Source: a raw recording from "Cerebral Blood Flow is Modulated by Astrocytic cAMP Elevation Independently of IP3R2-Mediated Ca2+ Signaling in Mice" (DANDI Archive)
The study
The authors express bPAC, a bacterial adenylyl cyclase that makes cAMP under blue light, in mouse cortical astrocytes by AAV. They ask whether raising astrocyte cAMP changes vessel diameter, and whether this needs calcium release through IP3R2. Knockouts, startle and whisker stimulation serve as comparisons.

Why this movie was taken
It is one of many recordings of blue-light pulses in awake IP3R2 wild-type and knockout mice. This is a wild-type female, 14 weeks, awake; somatosensory cortex from above, one-photon macroscope. Left: fluorescence of Pink Flamindo in astrocytes (brighter when cAMP rises); vessels are dark, single cells not resolved. Right: smoothed change in raw brightness from the first 18 s (mid-grey none, white brighter, black dimmer; -16.6% to +16.6%). Blue light is on from 18.9 to 19.9 s; the even flash then is light leaking into the camera. The clip is an excerpt, 0 to 119.2 s, 150 frames, four raw frames (5 Hz) averaged into each, about 0.8 s apart. Blood volume, movement and bleaching also alter brightness; motion and bleaching are uncorrected. Scale not recorded; the view may be rotated or mirrored.

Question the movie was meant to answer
Does brightness over the cortex and its vessels change after the blue-light pulse, and if so where, when, in which direction and for how long?

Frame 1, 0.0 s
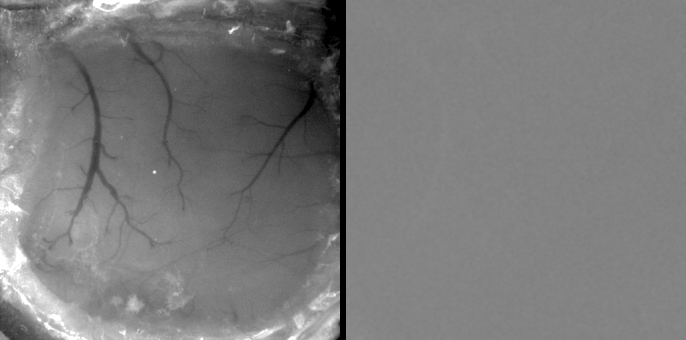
The filmed system is the neurovascular unit of an awake mouse's somatosensory cortex. Astrocytes fill the tissue and wrap its vessels with endfeet, placing them between neurons and the smooth muscle and pericytes that set vessel diameter. In other work, astrocyte signals, including calcium released through IP3R2, have been linked to vessel tone, though how much they matter is debated. Here bPAC will make cAMP inside astrocytes during a one-second blue pulse, bypassing the receptors that normally drive their adenylyl cyclases. Pink Flamindo should brighten if cAMP rises, and this wild-type animal still has IP3R2, so calcium release remains available.

The cortex is now at rest, 19 s before the pulse. Astrocyte reporter signal forms a diffuse sheet, while haemoglobin absorbs light in three main surface vessels and their tapering branches, leaving them dark; arteries and veins cannot be told apart with confidence from this view alone. The difference map is almost uniformly mid-grey, including along the vessels, so neither reporter signal nor blood volume departs detectably from baseline. Because blood absorbs the reporter's light, vessel widening could darken its path and overlying or neighbouring tissue, opposing a cAMP-driven brightening; the two will have to be separated by place and timing.

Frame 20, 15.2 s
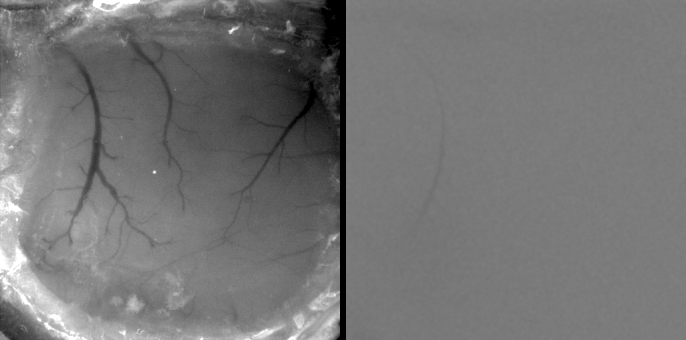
The vessels are fluctuating spontaneously before any blue light arrives, so the uniform map at 0.0 s caught them near their average, not in a fixed resting state. The largest vessel and its two branches darken slightly at 3.2 s, lighten by 4.8 s, darken most strongly at 7.2 s and again at 10.4 s, lighten at 12.8 s and are faintly dark again now. The other two vessels join the stronger swings. The cortex between vessels moves with them by 1 to 2%, and so does the non-neural rim, so part of each swing is shared by the whole view.

Each vessel changes with one sign along its length, without paired light and dark edges, and does not shift sideways measurably. Blood volume is the likelier cause of the extra change in the vessels: more or less haemoglobin would absorb more or less light. In other awake mice, spontaneous vasomotion near 0.1 Hz is interrupted by twitching and whisking (PMC11023696); these swings, every three to four seconds, are faster. The shared part could be scattered light, illumination or movement in depth. Reversals this quick, present even in the rim, give little support for astrocyte cAMP. A response to the pulse must outlast or exceed these swings.

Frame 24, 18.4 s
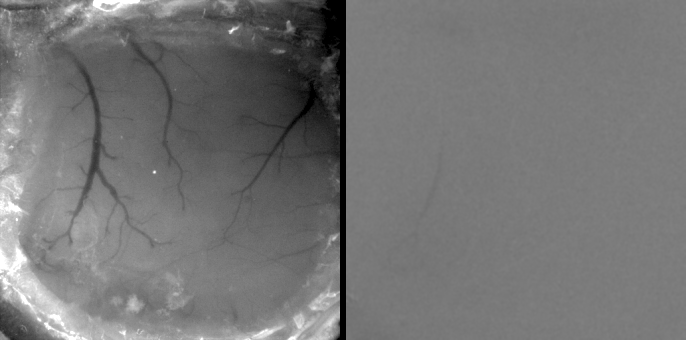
The resting cortex keeps up the same small vascular fluctuation right up to the pulse. The dark trace along the largest vessel disappears by 16.0 s, and the vessel stays close to its average until 17.6 s. At 18.4 s its lower trunk and one branch dim again, faintly, while the other two main vessels show no clear change. This dimming is no larger than the earlier swings, so it is probably another brief rise in blood volume, not a new event.

The flash is not yet visible, so the dimming cannot be attributed to bPAC. The astrocyte-filled cortex between vessels is about 1% below its average, as is the non-neural rim, so this gives no sign of a cAMP change; it is the latest swing on a slight downward drift, probably bleaching or illumination. Because the map is referenced to these same first 18 s, it reports departures from this animal's own average, not absolute vessel tone. The pulse therefore arrives with the large vessel marginally dark, and continued weak dimming there alone would be poor evidence of a response.

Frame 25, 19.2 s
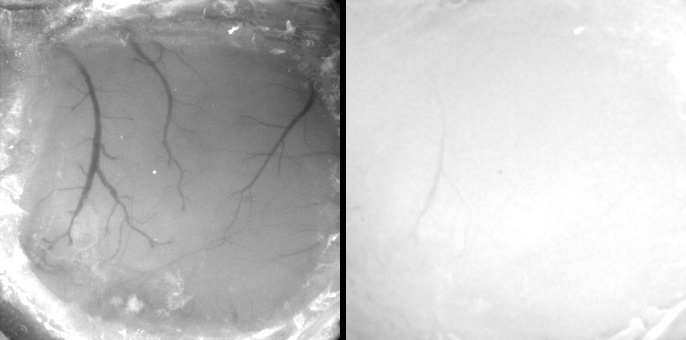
The blue pulse has begun, so bPAC in the astrocytes is presumably turning ATP into cAMP, though this frame cannot show it. The whole window and its non-neural rim brighten together by 12 to 16% within one frame, as expected from light leaking into the camera; Pink Flamindo signal should come only from expressing astrocytes. The flash reaches the top of the map's range in part of the cortex, so any early reporter rise is hidden.

The largest vessel's trunk and one branch still appear as a fainter line than their surroundings. They were already dim at 18.4 s, so this is probably leftover fluctuation or haemoglobin absorbing the stray blue light, not dilation triggered by cAMP.

In frog oocytes, bPAC activity decayed with a time constant of about ten seconds after a half-second flash (PMC8522238), so astrocyte cAMP could keep being made after the pulse. Any vascular effect needs further signalling to reach smooth muscle and should be sought once the flash clears. The mouse might also be aroused by the light itself.

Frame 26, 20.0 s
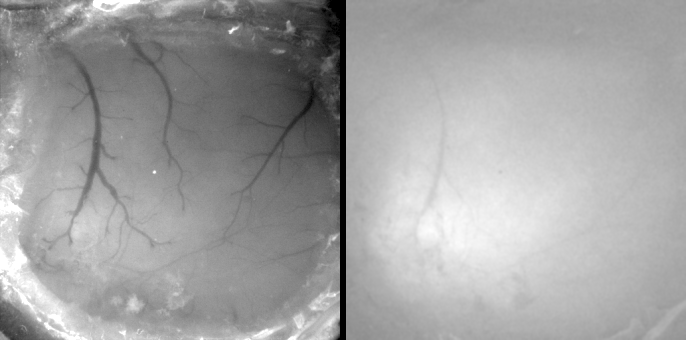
The astrocytes may now be showing their first cAMP rise. As the pulse ends, the brightening falls across the window but stays near 15% in a broad patch of cortex around the terminal branches of the largest vessel. The surrounding cortex and non-neural rim also remain above baseline, the rim by about 4%, probably because some leaked light is still averaged into this frame. The patch differs from the more even flash, so it could mark where bPAC and Pink Flamindo expression overlaps with the strongest illumination.

Uneven stray light could contribute. Blue light directly brightens R-GECO1, a calcium sensor also built on mApple, without any calcium change (PMC3586699); in HeLa cells, though, it caused little rise in Pink Flamindo without bPAC (PMC5544736). Persistence after the flash would exclude leakage, but not by itself this photoswitching.

The largest vessel still looks relatively dark, as a reporter-free, absorbing vessel would against brighter tissue, so dilation cannot be inferred. No calcium signal is measured, leaving IP3R2 involvement untested here.

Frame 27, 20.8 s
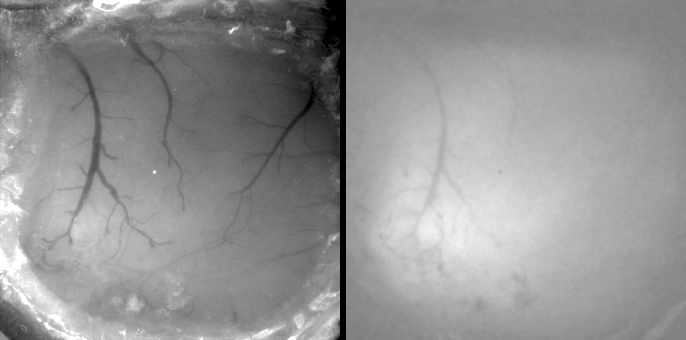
The astrocytes around the largest vessel's terminal branches hold their brightening, about 13%, a second after the blue light ended, so stray light can no longer explain it. The non-neural rim has fallen to within 1% of baseline and the more distant cortex has dimmed to about 4%, revealing a graded response strongest in that patch. This fits Pink Flamindo reporting cAMP made by bPAC where expression and illumination overlap best, with bPAC probably still active. Light-induced brightening of the sensor itself remains possible, and how slowly the signal decays will help separate them.

The largest vessel, its two branches and fine twigs within the patch now stand out more sharply, and the middle vessel appears faintly. The largest trunk is itself 5 to 7% brighter than baseline, only less raised than its surroundings, so most of this contrast probably comes from brighter astrocytes around vessels that lack reporter. Its visible width has not changed. Dilation is not shown.

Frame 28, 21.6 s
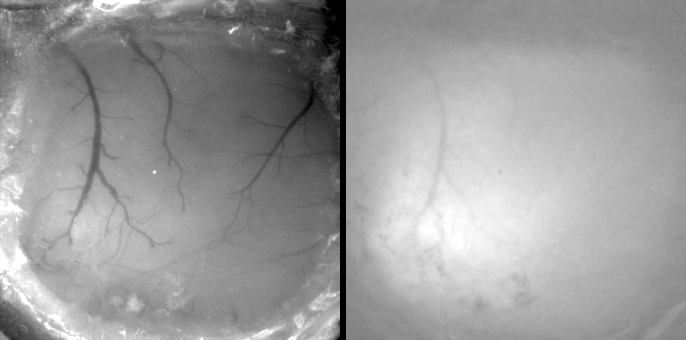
The astrocytes' Pink Flamindo signal is still climbing almost two seconds after the blue light ended. The cortex around the largest vessel's terminal branches rises by another 2%, the bright area spreads into neighbouring cortex, and more distant cortex gains about 1.5%. The upper non-neural rim gains almost 1% too, so part of this step is another swing shared by the whole view, but the patch gains most. A rise in the dark is what cAMP building up from still-active bPAC would produce. Sensor photoswitching alone should be greatest during the light and then fade, so that explanation weakens, though it could still contribute.

The vessels lose a little contrast as the tissue brightens: most fine twigs and the middle vessel's trace weaken, and the largest vessel and its side branch become slightly less distinct. This gives no support for dilation. Blood volume may be falling from its last dim phase, as in the spontaneous swings before the pulse, which would itself add some brightness; light scattered from glowing astrocytes could also fill in the vessels.

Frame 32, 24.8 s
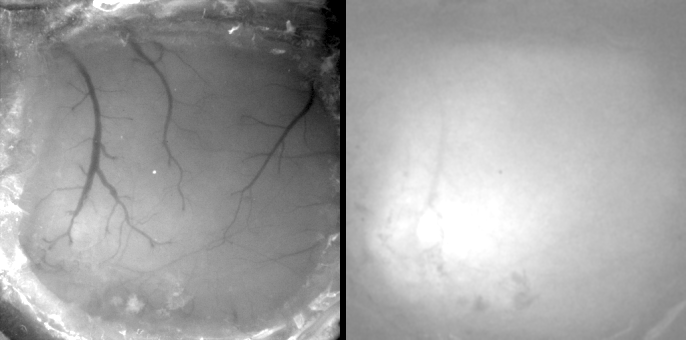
The astrocytes' cAMP response is still building almost five seconds after the light pulse. Around the largest vessel's terminal branches Pink Flamindo passes the top of the map's range, but the fluorescence itself is not saturated there and stands about 17% above baseline, against 13% at 20.8 s. Most of the rise was therefore already present one second after the light, and a slower gain follows. More distant cortex also gains, while the upper non-neural rim is only about 2% above baseline. Such a rise in the dark fits bPAC outlasting its pulse and further weakens photoswitching, although falling blood volume could add to the signal.

The rise is not smooth. At 23.2 s the patch dims slightly as the largest vessel and its side branch darken and the middle vessel shows faintly; by 24.8 s these traces have largely faded while the patch brightens. This resembles the pre-pulse swings riding on a slower astrocyte signal. The fading argues against sustained dilation so far, but does not establish constriction, because light scattered from surrounding astrocytes also brightens the vessels' paths.

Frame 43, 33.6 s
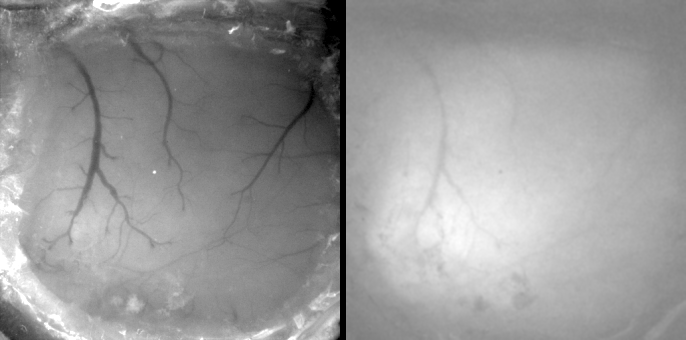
The astrocytes' cAMP signal reaches its high point so far at 28.0 s, about eight seconds after the pulse, and then begins to sag. Around the largest vessel's terminal branches Pink Flamindo peaks near 18% above baseline, hovers around 16% in alternating brighter and dimmer phases until 32.8 s, and falls to about 15% at 33.6 s. More distant cortex also dims. As bPAC switches off, phosphodiesterases could begin degrading cAMP faster than it is made.

Blood volume probably contributes to the swings. The patch dips at 25.6 s as the largest vessel darkens and peaks at 28.0 s as the vessel fades, repeating the earlier pattern; it dips again at 29.6, 31.2 and 33.6 s. In the last dip the trunk, both branches and part of the middle vessel emerge together. The rim shares a weaker version, so not all of each swing is blood. The trunk stays 6 to 13% brighter than baseline and its visible width stays within about 2% of it, so no sustained dilation accompanies the cAMP peak, although a very small one would be missed.

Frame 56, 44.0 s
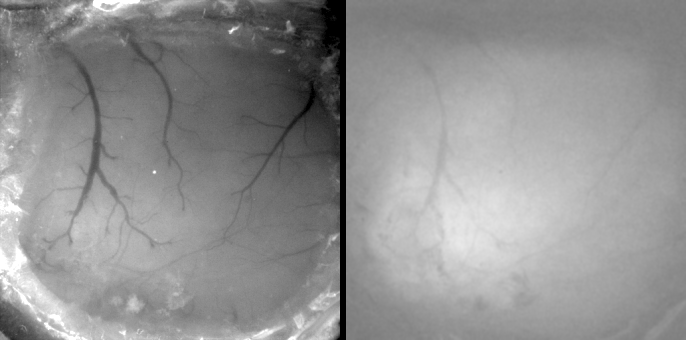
The astrocytes' cAMP signal is now declining slowly, with repeated swings riding on it. The patch around the largest vessel's terminal branches reaches the top of the range again at 36.8 s and, in part, at 41.6 s, when it still stands about 16% above baseline. The bright phases therefore hardly weaken, but the dim phases do: about 15% at 33.6 s, 14% at 38.4 to 40.0 s and 12% at 44.0 s. This fits phosphodiesterases outpacing fading bPAC, though bleaching could contribute.

The vessels disappear in both bright phases, with the largest trunk even faintly lighter than its surroundings at 40.8 to 41.6 s, and darken again by 38.4 and 44.0 s. Blood volume probably swings over about five seconds, faster than the vasomotion near 0.1 Hz reported in awake mice (PMC11023696). The rim brightens and dims with it by about 2%, so scattered light, illumination or movement in depth must contribute. At 44.0 s the largest trunk is still 4 to 7% brighter than baseline and no wider, so sustained dilation remains unsupported.

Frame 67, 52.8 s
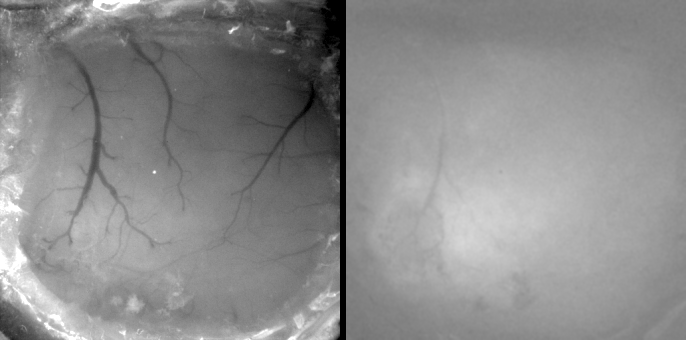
The astrocytes' cAMP signal keeps declining, but outlasts the one-second pulse by more than 30 seconds. Pink Flamindo stays brightest around the largest vessel's terminal branches. The patch rebounds to about 14% at 47.2 s, then each bright phase is weaker; by 52.8 s it stands near 10%, and it and the surrounding cortex are dimmer than in the dim phase at 44.0 s. This fits slow phosphodiesterase clearance as bPAC shuts off, with bleaching or greater blood volume possibly adding to the fall.

The largest vessel turns faintly lighter than its surroundings at 47.2 s, darker by 48.0 s, lighter at 49.6 s and darker again by 51.2 s in its lower trunk. The swings are thus irregular. A reversal within 0.8 s is fast for smooth muscle, and at 52.8 s the lower trunk is dark while the upper trunk is not, so blood volume alone may not explain them. The vessels do not shift sideways, however, so any movement would have to be in depth. The lower trunk is still about 5% brighter than baseline and no wider, leaving sustained dilation unsupported.

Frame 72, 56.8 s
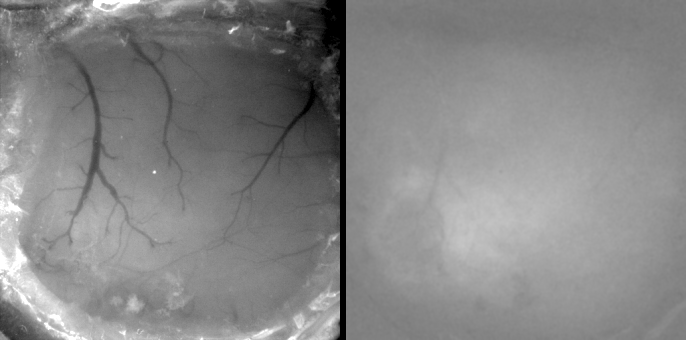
The astrocytes' cAMP signal keeps falling slowly, yet it remains above baseline about 37 seconds after the pulse. Pink Flamindo around the largest vessel's side branch falls from about 10% at 52.8 s to 8% at 56.8 s, less than half its highest value, with only a small rebound at 56.0 s. This fits continued phosphodiesterase clearance, with bleaching possibly adding to the loss; the last drop is shared with a swing of the vessels and rim, so it is not all cAMP.

The largest vessel's lower trunk fades by 54.4 s, vanishes at 56.0 s and darkens again at 56.8 s, while remaining about 3% brighter than baseline. These brief reversals still fit small blood-volume changes better than sustained dilation.

The cortex is not recovering evenly. The area beside the other terminal branch brightened as much as the side-branch patch at 28.0 s, but has now dropped to about 4%, and a sharp, fixed edge separates the two. Lower expression or reporter-free background should scale rise and fall alike, so they do not explain this on their own. Faster cAMP clearance there is possible; so is a lower cAMP peak hidden by a sensor near saturation elsewhere.

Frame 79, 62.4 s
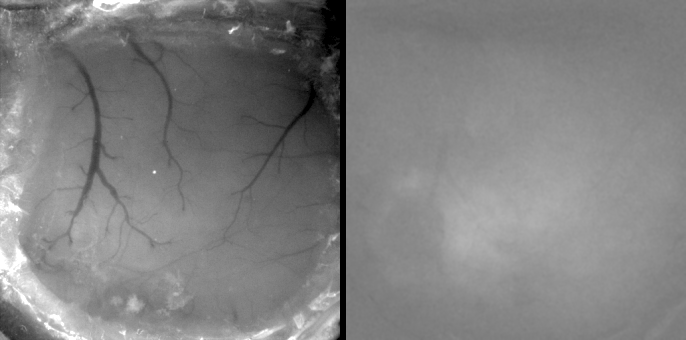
The astrocytes' cAMP signal continues its slow return toward baseline, with one more brief rebound on the way. Pink Flamindo brightens around the largest vessel's side branch until 58.4 s, then fades. By 62.4 s, about 42 seconds after the pulse, that patch is dimmer than at 56.8 s but still near 6% above baseline. Cortex around the other terminal branch is down to about 2%, and much of the upper window to 1 to 2%, so these areas stay ahead in their recovery. This fits phosphodiesterases clearing the remaining cAMP, with bleaching possibly contributing.

The rebound is probably not new cAMP synthesis: the largest trunk's dark trace vanishes as tissue brightens and returns by 59.2 s, and the rim brightens slightly too, as in the earlier swings. From 60.8 to 62.4 s, tissue dims by almost 1% while the trunk hardly changes against its surroundings, so this last loss does not simply follow the large vessel. Fading reporter signal or blood volume in unresolved small vessels could explain it. The trunk is still slightly brighter than baseline and no wider, leaving sustained dilation unsupported.

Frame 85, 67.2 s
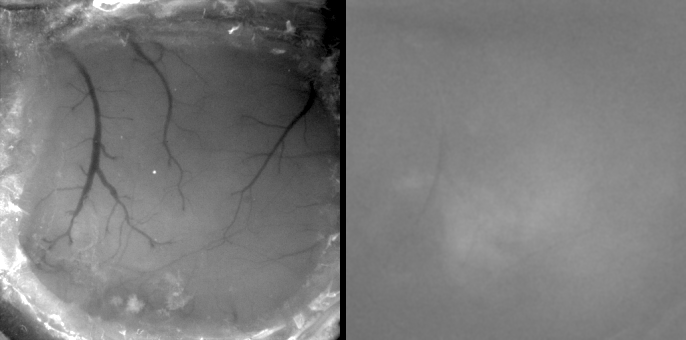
The astrocytes' cAMP signal keeps fading while the vessels make one brief, conspicuous swing. At 64.0 s all three main vessels lighten relative to their surroundings, including both branches of the largest, and lose about a tenth of their contrast. They stay so at 64.8 s, as the cortex brightens slightly, and mostly fade by 65.6 s. Less haemoglobin in the light path, from brief constriction or lower blood content, would explain both. Onset within 0.8 s in every large vessel would also fit a shift in depth as the mouse moves, but fixed bright features stay sharp and the vessels do not broaden, so simple blur is unlikely. The rim brightens too, so part of the change is shared by the whole view.

The largest vessel's lower trunk and one branch then darken by 66.4 s while its upper trunk stays faintly light. That mixed sign argues against uniform dilation, although the lower trunk now approaches or slightly crosses baseline.

Pink Flamindo is weaker at 67.2 s than at 62.4 s but still about 3% above baseline beside the side branch, 47 s after the pulse, consistent with slow phosphodiesterase clearance. Bleaching may contribute.

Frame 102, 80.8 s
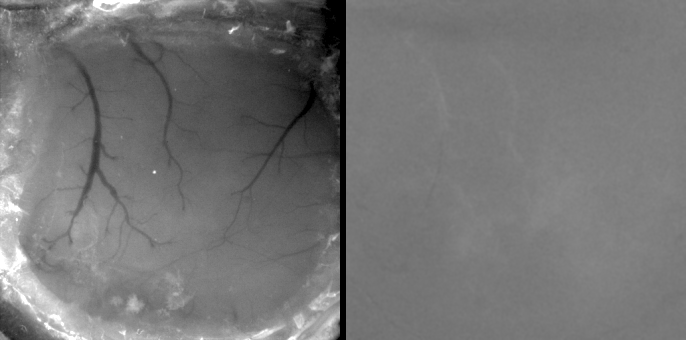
The astrocytes' cAMP signal has nearly returned to baseline about 61 s after the pulse. Pink Flamindo fades unevenly, with a marked drop across the cortex between 72.0 and 73.6 s, and by 80.8 s only faint brightening relative to the surroundings remains beside the largest vessel's side branch and near the middle vessel's tip. Phosphodiesterase clearance would explain the slow trend, but the rim shares about half of the abrupt step, which probably reflects blood volume together with illumination or movement in depth. Cortex elsewhere lies at or slightly below baseline, so bleaching or extra tissue blood may hide some residual cAMP.

The whole-vessel lightening at 64.0 s was not a one-off: the largest and middle vessels lighten clearly again at 69.6 s, the third faintly. The largest trunk's lower part darkens at 73.6 s, lightens by 76.0 s and is faintly dark again at 80.8 s, while its upper part and the middle vessel stay slightly light. With little astrocyte glow left to scatter into them, reduced blood volume better explains these light traces. The upper trunk and middle vessel also look about 3 to 4% narrower than before the pulse, the lower trunk hardly so. This suggests slight narrowing, too small and uneven to establish constriction, and gives no evidence of sustained dilation.

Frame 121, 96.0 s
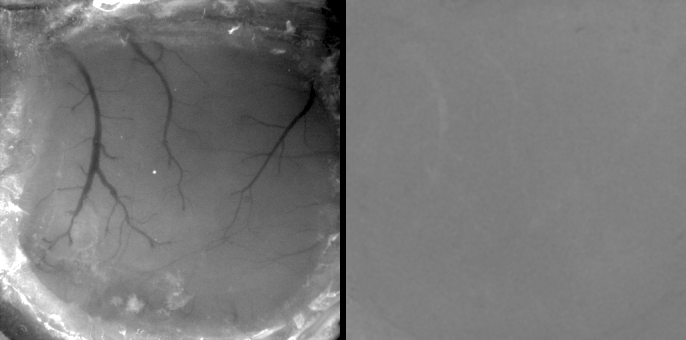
The astrocytes' cAMP signal has become almost indistinguishable from baseline about 76 s after the pulse. Pink Flamindo's faint patch beside the largest vessel's side branch is still just visible at 85.6 s but is lost by 96.0 s, leaving at most a trace near the middle vessel's tip. Phosphodiesterase clearance would explain this, although uncorrected bleaching means true recovery may differ.

The vessels make their strongest light swing since the pulse. From 86.4 s all three main vessels and many fine side branches lighten, most strongly at 88.0 to 89.6 s, and mostly fade by 92.0 s. They also narrow: the upper trunk by about 8 to 9%, the lower trunk and middle vessel by 4 to 5%. Blur would broaden them and stray light would leave their width unchanged, so brief constriction probably contributes. The upper rim brightens by almost 4% and nearby cortex by less, while the former Pink Flamindo patch does not, so slight movement or extra light near the rim is probably added there. The cause is unknown: whisking and fidgeting more often raise cortical blood volume in other awake mice (PMC7758068), and astrocyte cAMP is a poor explanation so late in its decline.

At 96.0 s only part of the largest trunk stays slightly light, so sustained dilation remains unsupported.

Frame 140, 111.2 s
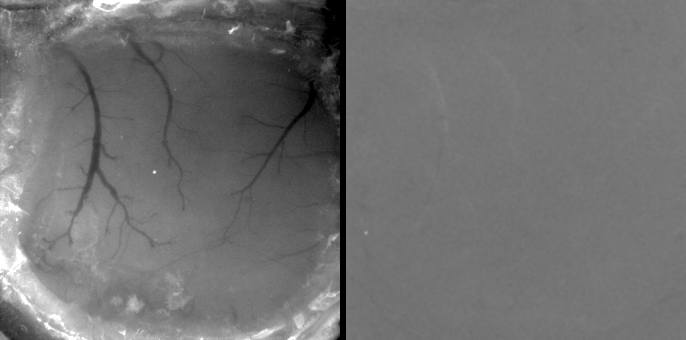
The astrocytes show no renewed cAMP response, while the vessels pass through another strong light swing, about 88 s after the pulse. All three main vessels are slightly light at 98.4 s, fade by 100.8 s, lighten briefly at 103.2 s and then strongly from 106.4 s to a maximum at 108.0 s. The upper non-neural rim brightens by about 3% and nearby cortex by less at that maximum, whereas the former Pink Flamindo patch beside the largest vessel's side branch hardly changes. As at 88.0 s, the vessels also narrow, the upper trunk by about 7%, the lower trunk and middle vessel by about 4%. Brief constriction is therefore likely, with slight movement or extra light near the rim probably exaggerating it.

By 111.2 s the whole cortex has dimmed to 1 to 2% below baseline, together with the rim. Extra tissue blood should spare the rim, and cAMP loss should be largest in the former patch, so the end of the swing plus slow bleaching or an illumination change is likelier. The largest trunk keeps only a thin light line, apparently along one edge, which could be slight displacement or narrowing. Neither late dilation nor lasting constriction is established.

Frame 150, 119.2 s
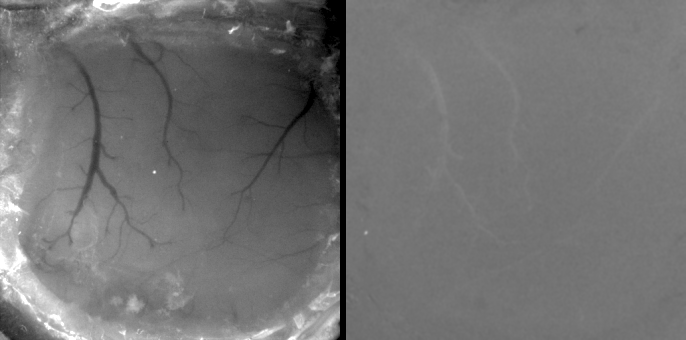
The astrocytes show no new cAMP signal about 99 s after the pulse; only the vessels keep fluctuating. The cortex does not recover lastingly from its dip at 111.2 s: it rises by less than 1% at 115.2 s, falls to about 2% below baseline at 116.8 s and ends 1 to 1.5% below it. The rim does much the same, so slow bleaching or an illumination change is likelier than cAMP falling below its resting level. All three main vessels lighten at 115.2 s, but by 116.8 s the largest trunk's lower part and one branch are faintly dark. These fade by 117.6 s, and by 119.2 s the trunk, side branch and middle vessel are light again, the third only faintly. Such fast, mixed reversals suggest small blood-volume changes, with movement in depth possibly contributing.

The late vessel traces are more often light than dark, and the upper trunk still looks about 3 to 4% narrower than before the pulse, the lower trunk not. Modest narrowing or tissue bleaching around reporter-free vessels remains possible.

Over the whole clip, the best-supported response is an astrocyte cAMP rise, peaking near 18% about 8 s after the light and nearly gone by about 60 to 75 s. Sustained dilation is not shown, and without calcium signals or knockouts this recording cannot test IP3R2.

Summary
In the neurovascular unit, astrocytes wrap vessels whose smooth muscle and pericytes set diameter. Here bPAC makes cAMP inside astrocytes, Pink Flamindo reports it, and haemoglobin in the vessels absorbs the light. Before the pulse (0 to 18.4 s), the astrocyte signal was steady apart from swings of 1 to 2% every three to four seconds, strongest in the vessels but shared by cortex and rim. During the light (19.2 s), the flash hid any response. One second after it, Pink Flamindo stood 13% above baseline around the largest vessel's terminal branches, and it kept rising in the dark to about 18% at 28.0 s. This fits cAMP accumulating while bPAC stayed active. The signal still reached 16% at 41.6 s, halved by about 56 s, was faint by 80.8 s and almost gone by 96.0 s, probably as phosphodiesterases cleared cAMP, with bleaching possibly contributing. The vessels meanwhile swung both ways. From 64.0 s they lightened repeatedly, and around 89 and 108 s they also narrowed by about 3 to 9%, probably through brief constriction, with movement or extra light near the rim adding to it.

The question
The movie answers this partly. For the cortex, the answer is clear: brightness rises widely after the pulse, most around the largest vessel's terminal branches (20.8 to 28.0 s). It stays at 12% at 44.0 s, is about 3% at 67.2 s and is nearly gone by 80.8 to 96.0 s, about 60 to 75 s after the light. The map clips near the peak, but the fluorescence itself does not. For the vessels, no sustained change is established. While cAMP is high the largest trunk looks darker than bright tissue, yet it is brighter than its own baseline and its visible width stays within about 2%, so only a very small dilation could be missed. Five other recordings of the study, two of them from knockouts, show a similar cortical rise and fall and the same relative vessel darkening, so neither appears to need IP3R2. One pulse without a no-light or no-bPAC comparison cannot prove cause.

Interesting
1. About three-quarters of the astrocyte signal is present one second after the light; the rest builds over seven seconds in the dark, then all falls slowly. Lasting bPAC activity (time constant about ten seconds in oocytes, PMC8522238) and slow phosphodiesterase clearance could set this course. I am fairly confident of the course, less of its cause. Phosphodiesterase inhibitors, shorter pulses and a cAMP-insensitive sensor would test it.

2. Two areas of cortex either side of a sharp edge between the largest vessel's branches rise equally (18% at 28.0 s) but fall at different speeds: 4% against 8% at 56.8 s. The same difference appears in another recording of this mouse. Uneven expression or background alone would not change the speed; a regional difference in cAMP clearance, or a sensor near saturation on the slower side, could. I am confident of the pattern, not its cause. Histology and graded light doses would help.

3. Large vessels lighten more often and more strongly after 64 s, when the cAMP signal is mostly gone. The two strongest episodes, around 89 and 108 s, come with narrower vessels, which blur or stray light would not produce, so I have moderate confidence in brief constriction there and little in a link to cAMP; arousal is one alternative. The rim brightened too, so some of the change is not vascular. Direct diameter measurements, behaviour tracking and no-light recordings would separate these.

